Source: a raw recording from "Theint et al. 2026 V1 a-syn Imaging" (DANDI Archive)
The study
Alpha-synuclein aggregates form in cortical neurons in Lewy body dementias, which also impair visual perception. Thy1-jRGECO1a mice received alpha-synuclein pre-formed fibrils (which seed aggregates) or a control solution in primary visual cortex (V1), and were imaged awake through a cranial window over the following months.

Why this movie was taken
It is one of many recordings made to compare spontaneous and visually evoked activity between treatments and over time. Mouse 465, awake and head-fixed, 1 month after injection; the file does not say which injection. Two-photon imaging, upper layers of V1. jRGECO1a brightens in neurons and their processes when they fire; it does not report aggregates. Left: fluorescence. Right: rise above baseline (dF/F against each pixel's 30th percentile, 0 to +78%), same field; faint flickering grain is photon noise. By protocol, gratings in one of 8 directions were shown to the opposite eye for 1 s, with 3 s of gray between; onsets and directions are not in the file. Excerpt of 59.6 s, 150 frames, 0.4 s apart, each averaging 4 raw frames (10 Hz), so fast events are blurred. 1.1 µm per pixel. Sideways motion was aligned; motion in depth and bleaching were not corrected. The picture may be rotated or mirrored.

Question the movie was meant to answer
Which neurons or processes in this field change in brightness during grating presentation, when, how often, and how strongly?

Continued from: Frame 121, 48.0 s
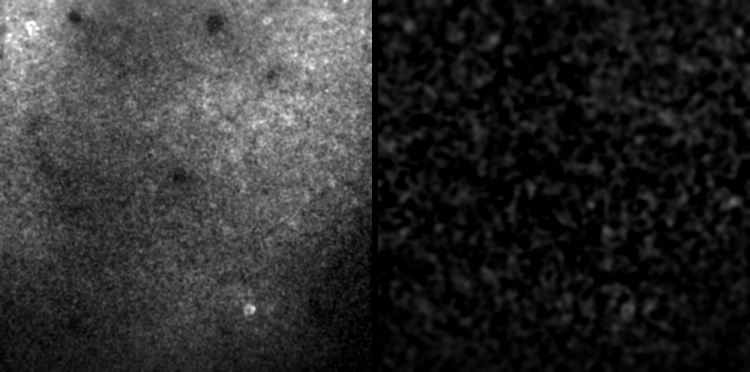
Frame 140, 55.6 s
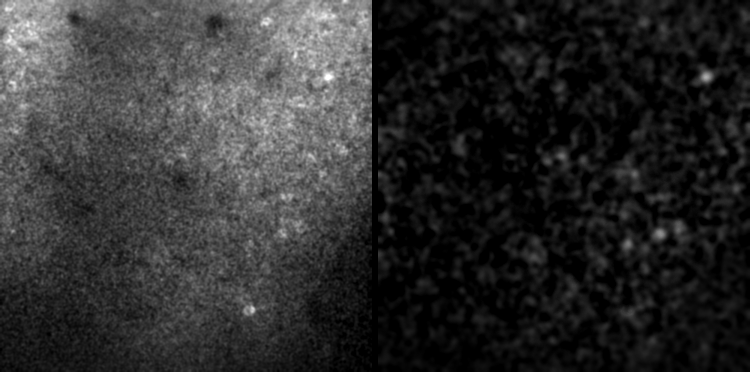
The network keeps flickering between modest broad rises and scattered cellular activity, then quiets. Neuropil jumps field-wide at 48.4 s to about 12%, right after the last wave, lifts again at 51.2 s to about 10%, and is otherwise low to moderate. At 50.4 s, with most of the field low, about nine compact elements are raised, probably spiking in a subset of cells. One central site had been climbing since 49.6 s and peaked at 50.0 s; by 52.0 s a new upper-central cluster is active instead.

The lower-border soma is raised repeatedly from 48.4 to 51.2 s, with a short process beside it, giving more support to one cell with its dendrite. Near the vessel-like patch, an upper-central element is weak at 52.0 s, rises at 53.2 s, peaks near 58% at 54.0 s and declines through 54.4 and 54.8 s to baseline, and a neighbour below peaks at 53.6-54.0 s and decays with it: two clear calcium transients. Near the lower border another site fires at 54.0 s and again at 54.8 s.

The left-edge element recurs at 49.2 and 54.4 s, probably from renewed spikes. A right-hand cell, active since 54.8 s, and a lower-right cluster, since 55.2 s, are still raised.

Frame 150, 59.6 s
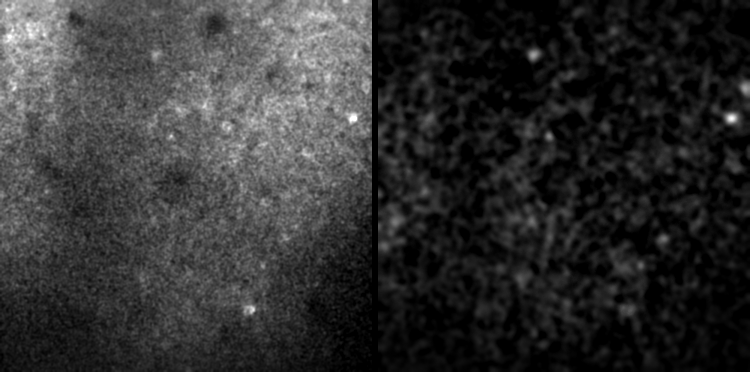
The network is recruited broadly twice more before the excerpt ends. Neuropil rises to about 10% at 57.2 s, is low from 57.6 to 58.4 s, rises field-wide again at 58.8 s and has partly subsided now. The 58.8 s rise falls on the 4 s series and could be grating-driven; the 57.2 s rise, equally large, does not, so gratings are not the only drive.

Single cells give clearer evidence. The right-hand cell peaks near 66% at 56.0 s, is at 41% at 56.4 s and near 19% by 56.8 s, a stepwise decay that fits calcium clearance after spikes; the lower-right cluster has mostly faded by 56.0-56.4 s. The lower-border soma is moderately raised from 56.8 to 57.6 s, then fades, another response. An elongated central element is brightest at 57.2 s, above 75%, halves by 57.6 s and is gone at 58.0 s, and a left-edge element rises at 57.2 s and peaks at 57.6 s. An element left of the upper-edge vessel-like patch stays raised in place from 58.8 s to now, as does a brilliant right-hand site that is still climbing, with no decay to test it.

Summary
Layer 2/3 neurons of V1 receive visual and arousal-related input. Spikes let calcium in, jRGECO1a brightens, and the signal falls as calcium is cleared, halving in about 0.11-0.18 s in V1 of anaesthetised Thy1-jRGECO1a mice (PMC6181368). Here the network alternated between quiet spells (notably 16.0-18.0, 28.0-30.4 and 44.0-45.2 s) and broad neuropil rises (including 2.8, 4.4-4.8, 11.6, 14.8, 18.8, 20.4, 26.8, 30.8, 34.8, 37.6, 41.6, 46.8-47.6, 48.4, 57.2 and 58.8 s). Small, changing groups of elements, most about 9-12 µm wide and so probably somata, brightened within and between these waves.

The firmest responses stayed in place and dimmed in steps: a left-edge pair (4.8-6.4 s), a different left-edge pair (14.8-15.6 s, one member again at 18.4-19.2 s), a lower-middle pair, a third lower-middle site about 20 µm from it (19.6 and 30.8-32.0 s), and two upper-central elements (53.2-54.8 s). Losses within 0.4 s fit this indicator. Across the field, brightenings fell more slowly than they rose, as calcium signals do, and resting somata and vessels kept their pattern. Small depth shifts remain possible but are not needed to explain the turnover.

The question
Largely answered for the population, partly for cells. Averaged over the fifteen 4 s cycles, neuropil steps up at 2.8 s of the clip's clock and every 4 s after, from about 4% to 10% dF/F; the field is brighter just after this time than just before in all 15 cycles. Two other recordings with gratings show a 4 s rhythm; two made in front of a black screen do not. Grating drive is therefore very likely, with onsets shortly before these times, though the file does not confirm them. Large waves at 4.8, 20.4, 37.6, 41.6 and 57.2 s lie off the series.

Single cells are less locked. One lower-middle pair member fired at least seven times (2.0, 4.8, 6.8, 12.0, 20.8, 23.2, 38.4-40.4 s) without following the cycle. An upper-right ring-shaped soma rose at 14.8, 26.8, 30.8 and 34.8 s, all on it, with one earlier rise near 2.0-2.8 s, a suggestive candidate. The lower-border soma was raised in four stretches (4.8-8.0, 18.8-23.6, 39.2-42.0, 46.8-57.6 s), reaching about 50%. The brightest sites reached the top of the 78% scale, so their true size is unknown. Direction preference cannot be read, and nothing here distinguishes the treatments.

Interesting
Much of the population activity ignored the grating cycle: the same mouse's black-screen recording a month later swings almost as much. Arousal or running could drive this; in other V1 work, neuropil fluctuates coherently over at least 200 µm without a stimulus (PMC5519560). Confidence is moderate. Pupil and wheel recordings with grating times would test it.

The two lower-middle elements often rose together, yet one sometimes led or rose nearly alone (24.8, 47.2 s). They could be neighbouring neurons sharing input. I am fairly sure they recur; event correlations in the unaveraged frames could test the coupling.

The lower-border soma stayed visible even when its dF/F was near zero. It could have high sensor expression or raised resting calcium. In other work jRGECO1a accumulates in lysosomes as bright, weakly responsive puncta (PMC4846379), which could add to its resting brightness but would not explain the soma-sized flashes elsewhere. Lysosomal and aggregate staining of the same cell would test these ideas.

